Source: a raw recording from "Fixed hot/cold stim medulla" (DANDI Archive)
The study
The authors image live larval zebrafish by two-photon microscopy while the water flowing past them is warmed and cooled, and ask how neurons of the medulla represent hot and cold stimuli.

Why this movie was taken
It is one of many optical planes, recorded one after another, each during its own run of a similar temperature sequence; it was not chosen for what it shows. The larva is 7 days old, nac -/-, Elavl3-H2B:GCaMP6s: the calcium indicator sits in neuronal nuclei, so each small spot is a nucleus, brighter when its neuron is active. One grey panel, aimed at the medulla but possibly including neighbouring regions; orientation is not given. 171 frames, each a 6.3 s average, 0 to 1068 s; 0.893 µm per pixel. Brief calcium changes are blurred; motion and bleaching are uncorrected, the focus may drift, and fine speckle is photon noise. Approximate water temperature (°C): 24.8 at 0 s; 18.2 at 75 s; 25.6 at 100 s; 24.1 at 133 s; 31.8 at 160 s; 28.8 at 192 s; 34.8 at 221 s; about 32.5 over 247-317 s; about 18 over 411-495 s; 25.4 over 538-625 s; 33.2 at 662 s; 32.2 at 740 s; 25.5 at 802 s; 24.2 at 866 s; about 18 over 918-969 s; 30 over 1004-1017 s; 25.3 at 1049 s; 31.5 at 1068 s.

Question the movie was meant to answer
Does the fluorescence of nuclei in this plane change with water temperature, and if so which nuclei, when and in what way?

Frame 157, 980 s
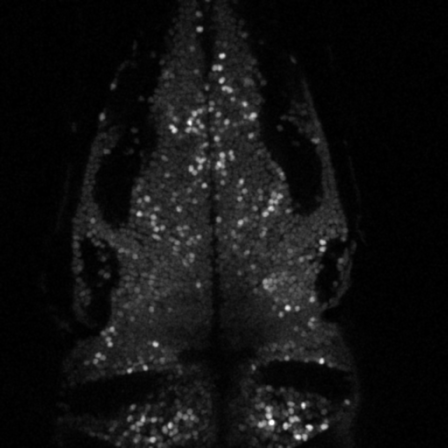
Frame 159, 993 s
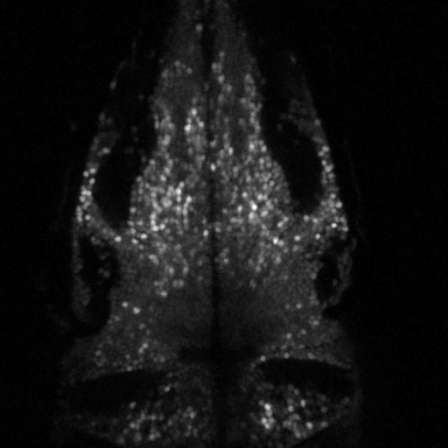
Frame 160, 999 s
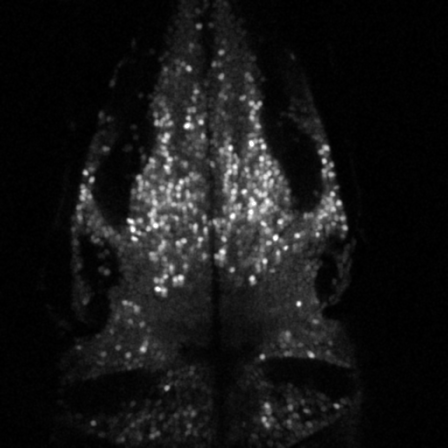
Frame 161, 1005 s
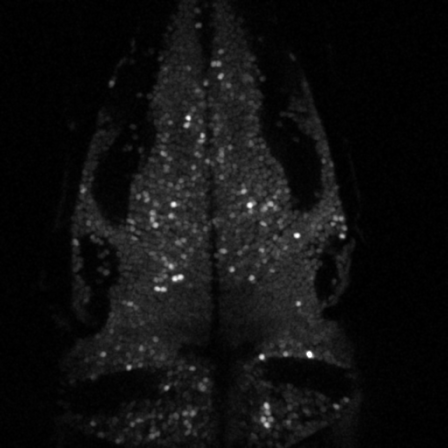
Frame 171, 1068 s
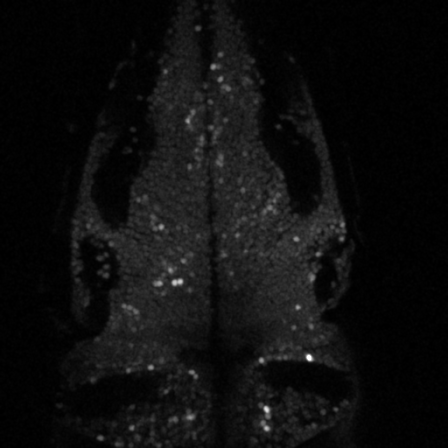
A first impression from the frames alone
Fast warming out of the cold coincides with a bilateral hindbrain burst. Between 986 and 993 s cells light up throughout both halves while the cold core is draining, as water climbs from 18 toward 30 °C. According to my earlier notes, three other planes of this fish burst at the same moment of the rewarming. Earlier heating to similar temperatures did not do this in this plane, so rate or release from cold may matter more than warmth. Smear along the body axis points to a struggle or swim attempt.

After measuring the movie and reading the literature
Fast rewarming triggers a hindbrain burst with movement
In one larval zebrafish, the fastest warming out of the cold was met in 4 of 4 separately recorded brain planes by a brief two-sided hindbrain burst with a twitch-like image smear at the same moment, but in neither of two single planes from two other fish.

Two things could not be tested: whether warming rate or release from cold is the trigger, and whether the tail moved. Generality came out against: neither of two other fish showed the event.

What is seen is strong but belongs to one animal. As cold water is rapidly rewarmed, cells across both halves of the medulla light up for two frames and fall silent. Medulla brightness goes from 0.0840 to 0.1825 and back to 0.0857, the brightest medulla frame of the movie being in the burst; 139 of 293 nuclei jump at frame 159. The pattern is mirror symmetric (217 left, 210 right tiles; r = 0.88). It starts at about 993-999 s, at a nominal 25-28 °C, on the steepest ramp (0.42 °C/s).

In 4 of 4 planes of fish 89, each a separate run, burst and body-axis smear fall in that same frame. No other frame reaches three of four planes at any of six thresholds, and random shifts never gave four. In the other six warming ramps only 2 of 24 plane-ramps had such an event, both near peak heat.

A mere shift in position is unlikely. The image does drift, and a step of 1.0-3.2 px follows in all four planes, but between frames 159 and 160, after brightness has begun to rise; tiles return to baseline at frame 161 with the displacement unchanged, and fish 88 drifts similarly without a burst. A depth shift cannot be measured, and the very quick fall may partly reflect cells leaving the plane. Averaging over 15 raw frames can make the streaks but not the added brightness.

The smear matches about 2 px of motion, and a smeared burst at 754 s, without warming, engages overlapping nuclei (r = 0.52). The simplest reading is a struggle or strong swim attempt, sometimes occurring otherwise, and reliably evoked by this ramp in this fish. This is inference; a flow jolt peculiar to its mounting is not excluded. The burst should not be read as a temperature code.

That rate or cold release matters more than warmth stays open: the effective ramp is at once fastest, largest, from cold and after a hold. Fish 88 and 90, one plane each and differing in age and depth, showed no burst with smear on the same ramp, although equal motion would have been detected. I lowered the novel reading to 0.25.

The record holds no results, and no source paper was found. Nearest opened is PMC4294643: larvae move faster in hot zones. What is left as new is a repeatable neural burst during rapid rewarming through mild temperatures, in one fish.

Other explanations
1. Position or focus shift alone (about 5%). For: image displacement peaks at frame 160 (5.7 px), and a 1.0-3.2 px step falls between frames 159 and 160 in 4 of 4 planes. Depth shift cannot be measured. Against: mid-field position changes little or slightly backwards from 158 to 159, when tiles already rise (3.6 to 3.4, 2.4 to 1.8, 2.4 to 2.6, 3.4 to 4.0 px in planes 8, 16, 1, 11); responding tiles are back to 0.99-1.08 of baseline at frame 161 while displacement stays at maximum; fish 88 drifts 3.6 then 5.2-5.6 px without burst or smear.
2. Flow or valve jolt moving the fish (about 10%). For: time-locked. Against: 0 of 2 other fish smear on the same programme, though jitter of +-2 px would have been detected (z 5.4-7.0 fish 88; 3.8-6.0 fish 90). A jolt peculiar to fish 89's mounting is not excluded.
3. Coincidental spontaneous struggles (below 2%): checks.
4. Thermosensory population response without movement (about 3%): smear in 4 of 4 planes is against it.
5. Carry-over of cold activity: rejected; r = -0.17 with the cold response, and cold activity is falling through frame 158.

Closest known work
Nearest opened: PMC4294643 (passages). Larvae avoid zones above 30.5 °C and move faster at 34.5-36.5 °C. Same: warmth-related locomotion in larvae. Left as new: neural burst, rapid rewarming from 18 °C, nominal 25-28 °C at onset.
PMC6134141 (opened, passages): hindbrain cells locked to locomotion in restrained larvae; struggles seen and excluded. Same: motor-related hindbrain recruitment. Differs: visual drive; no temperature.
PMC5025543 (opened, passages): heat and cold as stressors; behaviour and cortisol only.
PMC8996001 (opened, passages): gradual cooling with calcium waves in pretectum and hindbrain; no rewarming burst in the passages read.
PMC12393609 (abstract in search only, not opened): tail movement with many active neurons under sensory overload.
Earlier heat-evoked swimming and rate-sensitive heat cells in larval zebrafish are recalled from memory only, not tested.

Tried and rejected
Burst score over a 9-frame median alone: broad cold peaks (69-75, 408-414, 923-929 s) also score and align; replaced by burst plus smear.
Detector check: synthetic +-2 px motion is detected in planes 8 and 1 of fish 89 and in fish 88 and 90. Fish 88 gave no real combined event at z>3 and 3 at z>2; fish 90 gave 7 at z>3.
Averaging, projection, excerpting: each frame averages 15 raw frames of one plane, no projection. Averaging a moving sample makes streaks but does not add mean brightness (medulla 0.0840 to 0.1825). One fixed contrast, no frame normalisation; 2 and 60 saturated pixels at frames 159-160. Onset order within 6.3 s is lost.
Measurements against my reading: 754 s burst without warming; 2 of 24 other plane-ramps positive; position step at 159-160 in 4 of 4 planes; 0 of 2 other fish; near-complete fall within one frame, faster than I would expect of H2B-GCaMP6s (expectation from general knowledge), so some cells may have left the plane. In fish 88 and 90, 86/955 and 47/1534 tiles rise at frames 159-160, slower and without smear.
A possible shared burst at 741-754 s (plane 8, fish 88, fish 90) was not pursued. A check returned nothing and was rerun as a check.

